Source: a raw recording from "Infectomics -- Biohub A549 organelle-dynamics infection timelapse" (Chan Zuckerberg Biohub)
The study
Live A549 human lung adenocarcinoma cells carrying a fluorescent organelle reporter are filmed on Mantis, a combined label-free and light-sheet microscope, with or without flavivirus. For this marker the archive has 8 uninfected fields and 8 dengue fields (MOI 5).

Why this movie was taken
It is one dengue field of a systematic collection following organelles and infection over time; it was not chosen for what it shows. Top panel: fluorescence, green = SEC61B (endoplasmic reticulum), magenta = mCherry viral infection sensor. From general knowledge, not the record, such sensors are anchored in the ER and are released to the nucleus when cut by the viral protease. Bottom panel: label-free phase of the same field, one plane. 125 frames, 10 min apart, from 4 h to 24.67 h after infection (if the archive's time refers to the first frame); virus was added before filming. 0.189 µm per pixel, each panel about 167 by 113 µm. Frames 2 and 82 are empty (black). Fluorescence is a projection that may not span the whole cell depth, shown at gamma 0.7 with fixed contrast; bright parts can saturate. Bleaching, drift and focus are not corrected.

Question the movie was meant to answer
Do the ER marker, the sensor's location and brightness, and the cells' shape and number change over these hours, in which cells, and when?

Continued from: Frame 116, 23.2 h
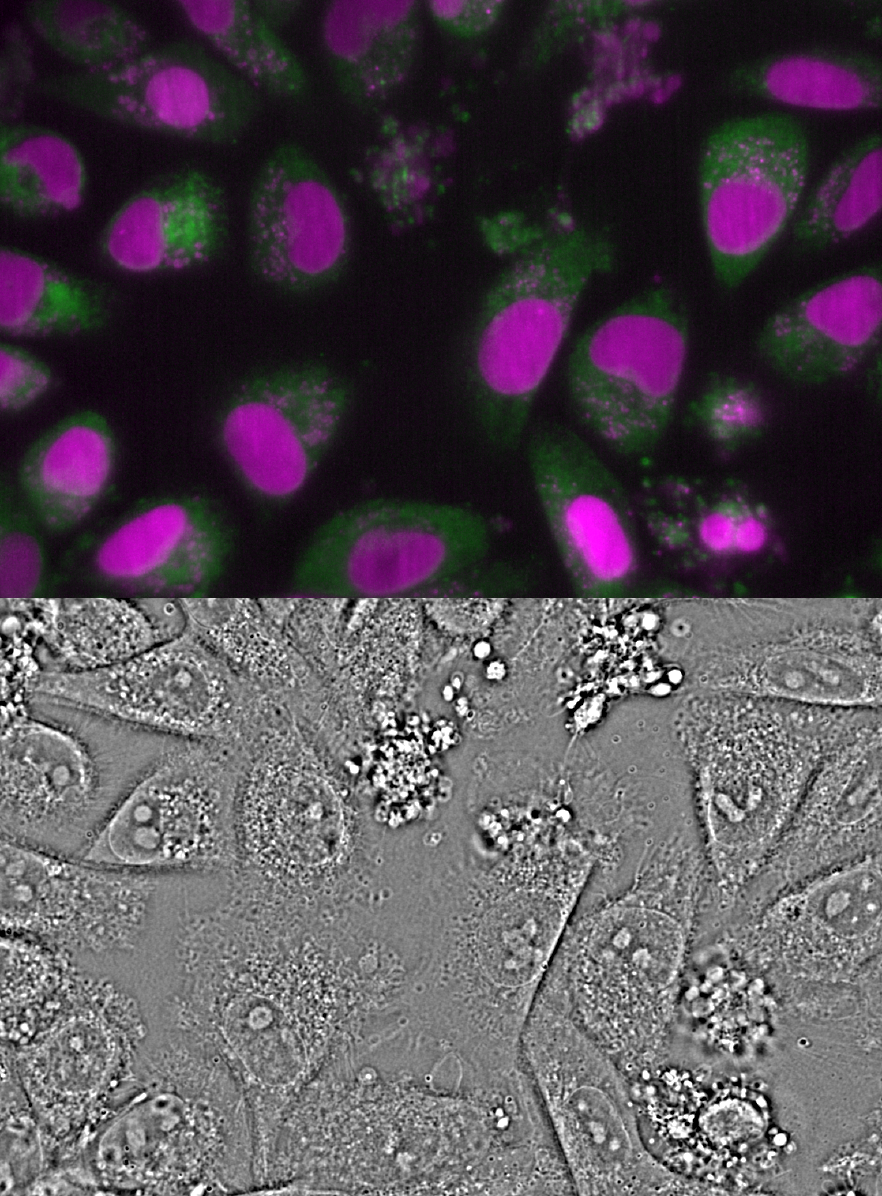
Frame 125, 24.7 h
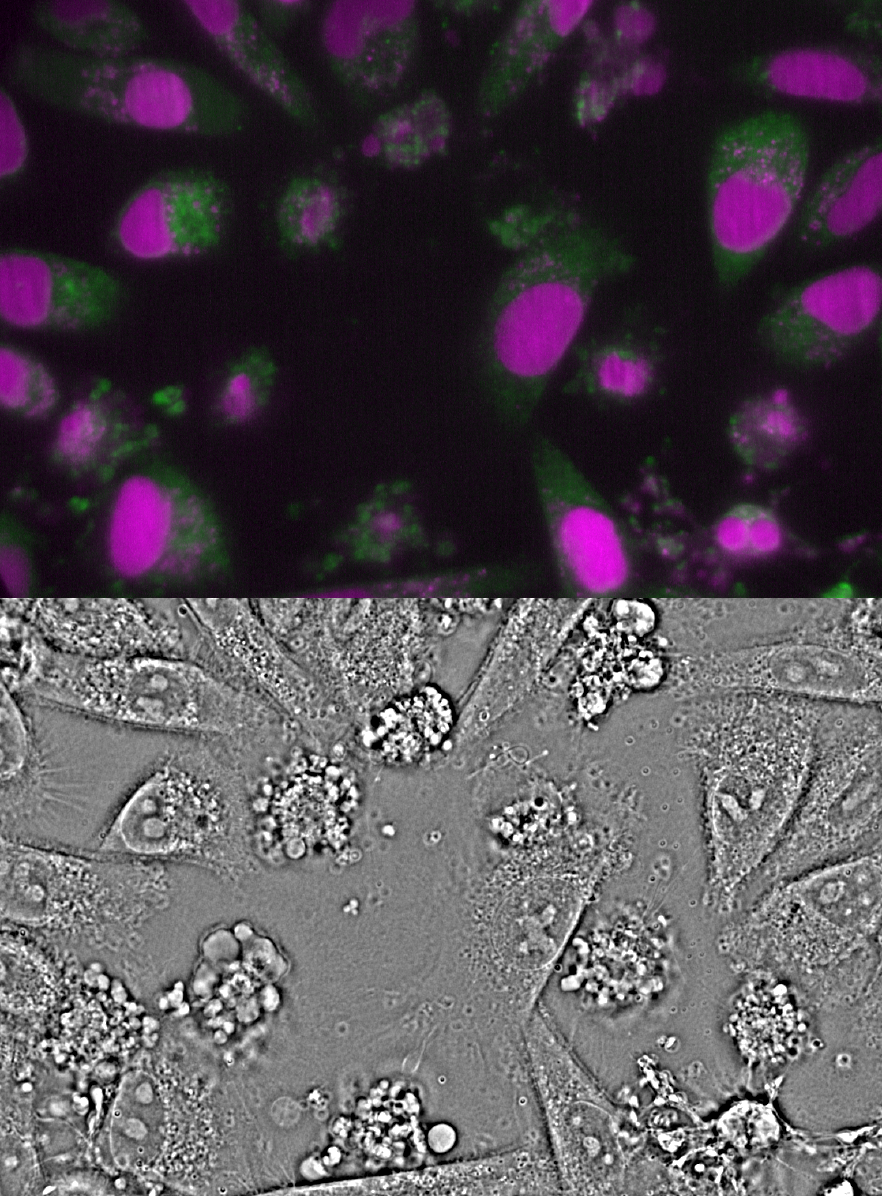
Death peaks as the movie ends: five more sensor-positive cells collapse in 1.5 h, leaving corpses around bare substrate. The bottom-centre cell blebs by 23.7 h and the notched-nucleus cell right of centre by 24.0 h. The small lower-left cell, a daughter of the 18 h division, follows by 24.2 h, the left-of-centre cell by 24.3 h, and the cell below it, still spread with a filled nucleus at 24.3 h, by 24.7 h.

Some give long warning. The left-of-centre nucleus has lost about half its sensor since 20.5 h before it indents and collapses, and the bottom-centre nucleus faded similarly; surviving neighbours lost far less. The lower-left nucleus shrinks as sensor haze surrounds it at 24.0 h, probably from a failing nuclear barrier. Fast contraction and small sensor cores still suggest apoptosis. Two uninfected fields of this collection show only an isolated blebbed or rounded cell by this hour, so accumulating viral stress is likelier than culture or imaging stress alone.

The brightest nucleus survives while the dim bottom-centre one dies, so sensor brightness remains a poor predictor. The small left-hand cell that filled its nucleus last also survives, with SEC61B packed beside the nucleus where phase shows coarse granules: possible viral remodelling, but not diagnostic.

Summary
Dengue makes its proteins at the ER, and its protease should cut the ER-anchored sensor, freeing mCherry to enter the nucleus. At 4.0 h these A549 cells form a nearly continuous sheet with lacy ER, sensor in puncta over a weak ER haze, and a weak nuclear baseline. One cell above the gap leads, its nuclear sensor rising from about 5.8 h and doubling by about 7.2 h. Most central nuclei double by 10.0 h and many others follow by 14.3 h, some while cytoplasmic sensor fades, as cleavage and import predict. A similar reporter in U2OS cells starts to move at about 8 h (PMC9640912). Meanwhile the cells crawl, nearly close the gap and divide (at least four divisions between 7.5 and 10.2 h); a strongly sensor-positive cell divides as late as 17.7–18.3 h. Death begins at 17.8 h: cells pull in and bleb, usually within 10–20 minutes, which suggests apoptosis. About 13 cells collapse, eight of them after 21.2 h, leaving corpses around bare substrate at 24.7 h. Accumulating viral stress probably drives this.

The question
Largely answered. Sensor location and brightness change clearly: nuclei are weak at 4.0 h, one stands out at 7.3 h, most are filled at 14.3 h, and nearly all survivors are filled at 24.7 h. One small left-hand nucleus is still dark at 14.3 h and fills slowly after about 17 h. In two uninfected fields nuclei stay dark and lose signal, so nuclear filling belongs to infection. Cell shape and number also change clearly: division comes first, then collapse from 17.8 h (19.8 and 24.7 h frames), whereas those uninfected fields show only an isolated blebbed or rounded cell. A dengue field without the sensor has only a few corpses by 24.7 h, so how much the sensor itself or field-to-field variation adds to death is open. SEC61B shows no infection effect: it dims about threefold by 17.3 h, much as in uninfected cells, so bleaching probably dominates, and ER patches come and go with no structure recognisable as viral. The loss of peripheral detail at 19.8 h was largely focus.

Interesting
First, death follows the time of sensor release better than its brightness. Of eight tracked cells filled by about 10 h, seven die, including the first of all at 20.0 h; of seven filled later, three die, counting one through its daughter. Yet the brightest nucleus survives, and a cell that filled around 14 h dies by 21.2 h. Time since infection took hold may matter more than protease signal. The numbers are small, so I am only moderately sure; tracking more fields with viral RNA staining and a caspase reporter would test it.

Second, some nuclei lose sensor long before collapse: the right touching cell by more than a quarter (15.8–17.7 h), and the left-of-centre and bottom-centre cells by about half over 3–4 h from about 20 h, while survivors change less. Their nuclear barrier may fail early, as it can in apoptosis (PMC7184752), but cytoplasmic sensor does not visibly rise, so turnover or reduced synthesis is equally possible. I am sure of the dimming, unsure of its cause; an independent nuclear-localised protein, a lamin marker and caspase inhibition would test it.

Third, a cell with a filled nucleus divides at 17.7–18.3 h, both daughters regain nuclear sensor, and the lower one dies by 24.2 h. This suggests protease activity does not block mitosis and that division could pass infection on. I am sure of the division, fairly sure of infection; tracking daughters and then staining NS3 and double-stranded RNA would test it.

